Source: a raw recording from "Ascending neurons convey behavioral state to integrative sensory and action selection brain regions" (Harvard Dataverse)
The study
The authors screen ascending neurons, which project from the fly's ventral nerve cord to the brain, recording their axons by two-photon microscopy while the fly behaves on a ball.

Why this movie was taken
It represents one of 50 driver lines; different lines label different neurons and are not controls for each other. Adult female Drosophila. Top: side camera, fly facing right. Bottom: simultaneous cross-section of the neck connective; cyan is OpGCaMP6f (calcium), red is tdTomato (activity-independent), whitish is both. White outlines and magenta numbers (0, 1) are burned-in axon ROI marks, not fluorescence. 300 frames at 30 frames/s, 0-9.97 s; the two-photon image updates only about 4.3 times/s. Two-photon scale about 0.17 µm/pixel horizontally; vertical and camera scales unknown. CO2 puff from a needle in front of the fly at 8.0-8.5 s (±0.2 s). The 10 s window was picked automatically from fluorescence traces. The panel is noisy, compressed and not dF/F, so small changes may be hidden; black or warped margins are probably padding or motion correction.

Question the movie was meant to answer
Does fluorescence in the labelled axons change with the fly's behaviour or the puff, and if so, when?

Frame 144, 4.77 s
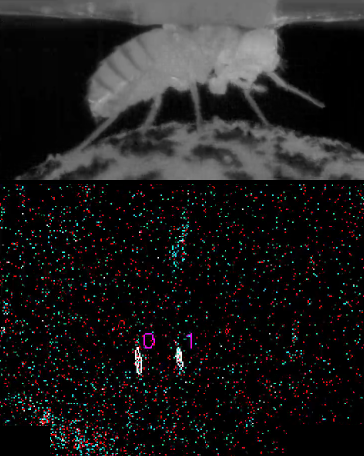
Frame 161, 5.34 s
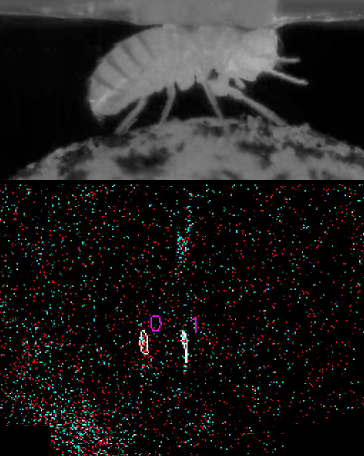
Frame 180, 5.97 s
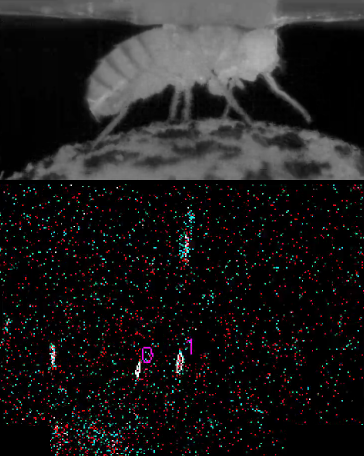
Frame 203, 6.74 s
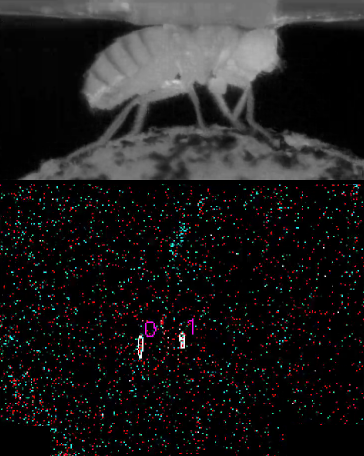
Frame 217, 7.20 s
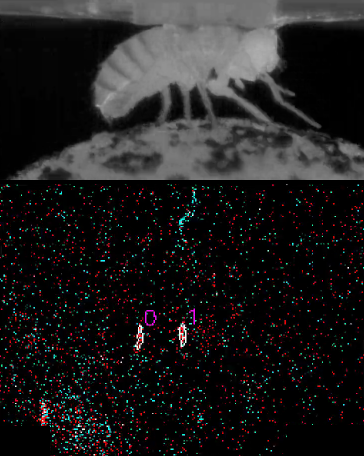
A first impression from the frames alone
Position-matched comparison: OpGCaMP6f gain in forward walking but not in backing. Frames: OpGCaMP6f rises relative to tdTomato in the axons, most clearly axon 1, during forward walking (about 3.6-5.1 s, again at 6.24 s). At 8.24-8.54 s the pair sits, by eye, in almost the same place sideways and vertically as at 3.70 and 4.77 s, yet tdTomato dominates while the fly backs up. The standing images at 1.97-2.53 s are also at a similar height without the gain. In-plane position alone therefore does not explain the gain, and the notes did not make this comparison. Inference: the axons may report forward drive, or a forward-walking state, rather than leg movement in general. The gain spans the brief halt at 4.4-4.5 s, which fits a bout-level signal or slow calcium decay better than a step-by-step one. Caveats: few pixels, window noticed after the fact, and tilt or out-of-plane motion is not matched.

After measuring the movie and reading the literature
Walking-related axon calcium gain; forward-only claim not shown
In one fly, a calcium signal in one of two marked nerve-cord-to-brain axons rose in four of four images during part of a walk, but in none of six images earlier in the same fast forward walk, and the 'backing' used for comparison looks partly like turning during an air puff, so the clip does not show that these axons report forward walking specifically.

The tests that would settle the claim cannot be run here: there is one fly, one movie of this line, no calcium-insensitive control and no ball-sensor data. The one test available, whether the signal stays up throughout forward walking, went against the claim for axon 1.

The reader saw the calcium reporter rise in two axons while the fly walked forward, and not while it backed up with the axons in the same place. A rise is there. Among 44 two-photon images, axon 1 is above its resting range in 4 of 4 at 4.27-4.97 s, against 1 of 12 at rest. Four of five versions of the measure put at least 3 of 4 images above range; the fifth gives 2 of 4 with no significant run (p 0.27), and another is borderline (0.063). Axon 0 is weaker and starts earlier, near 3.57 s. The position match is sound: 4 of 4 forward images high, 0 of 3 at 8.23-8.70 s. But 3.57 s is matched, forward and low.

Fast forward walking begins near 2.7 s, and axon 1 is high in 0 of 6 images from 2.87 to 4.03 s; overall 5 of 13 forward images are high. An indicator rise of 0.14 s does not explain that. At 5.43-5.67 s, with the ball reversed, the index is high in 2 of 2 images, although the other four measures are not. Grouping all reversed images removes the axon 1 contrast (p=0.53) but not that of axon 0 (p=0.011).

The 'backing' is also a poor control. Ball texture then moves 9 px/frame near the top and 25 lower down, unlike straight forward walking, so a sizeable turn is likely, and it overlaps the CO2 puff. One camera cannot separate these fully.

Could processing produce it? Partly. The panel is a compressed, thresholded rendering with outlines hiding pixels, in a window picked from fluorescence traces, which favours clips with a rise. Red pixels fall about 30% as cyan rises about 20%, so out-of-plane motion or tilt is a live rival (22%).

Seen: a short ratio change in one pair of axons. Untested: that it is calcium, and what drives it. The nearest paper opened is the source, PMC10076225, which separates forward from backward walking for 50 lines and describes walk and turn ascending neurons; its figures, unseen here, should include this line. I judge a weak, locomotion-related change most likely (50%), and forward drive specifically 15%. The authors' archived full-trial recordings would decide it.

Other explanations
1. Forward-walking signal as proposed: 15%. For: axon 0 index correlates with net forward speed (r 0.50-0.53, p 0.03-0.05); 0/3 axon 1 images high at 8.23-8.70 s against 4/4 position-matched forward ones. Against: axon 1 0/6 in the first forward stretch and 1/3 in the last; a 0.14 s indicator rise cannot explain the delay; comparison bout confounded by turn and puff.
2. Direction-of-turn signal (axon 1 favoured when the ball's near side moves rearward): 13%. For: 4.6-5.1 s has a turn-like flow profile. A correlation with fitted yaw (r 0.41-0.56, p 0.03-0.10) is weak support only, because those fitted angles saturated and depended on the strip used. Against: the axon 1 minus axon 0 difference does not track fitted yaw (p 0.23-0.90).
3. Out-of-plane motion, tilt, sampling of another axon section, noise and outline masking: 22%. For: red falls about 30% while the ratio rises; outline areas run from 30 to 212 px, interiors often under 50; one-image spikes occur, including 1/12 at rest; an unmarked dorsal patch brightens in both channels during movement. Against: four successive images agree, and interior cyan itself rises.
4. Suppression by the puff during backing: not testable, because values at 8.2-8.7 s simply equal rest; included in the remaining few per cent.

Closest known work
Nearest: PMC10076225 (opened, passages read). Same experiment; walk ANs (SS29579) and turn ANs (SS51046) are the described kinds, in other lines, from whole-trial regression. Left as new: at most the time course of one R36G04 pair in one 10 s clip, which the paper's unseen figures may already summarise.
PMC6197219 (opened, passages read): same cross-section imaging in the neck connective; MDNs go with backward walking, A1/DNa01 axons with forward walking and with turns to their own side. Differs: those are descending cells; its MANs are another line.
PMC12778575 (title and abstract opening only): descending steering neurons.
PMC11185702, PMC12222017 (abstract openings only): connectomes, no activity in what was read. A search for the line name found no dedicated paper.

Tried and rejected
Full 3D ball-rotation fit: recovered six synthetic rotations, but on real frames the pitch/yaw split changed with the strip used and the first search saturated at +/-9 degrees of yaw; fitted angles are therefore weak evidence. Axon 1 minus axon 0 against turning: no relation. In-plane position and outline shape as sole cause: rejected, low R2. Held images: counted as 44 images, not 300. Background brightness: nearly flat. Other lines as controls: invalid. First ball-flow estimate saturated at +/-12 px/frame, replaced by a wider search. Changing pixel threshold and box size: most versions keep the 4.27-4.97 s run, but one gives p 0.27. Own first draft said red fell only modestly; a check shows about 30%, corrected.

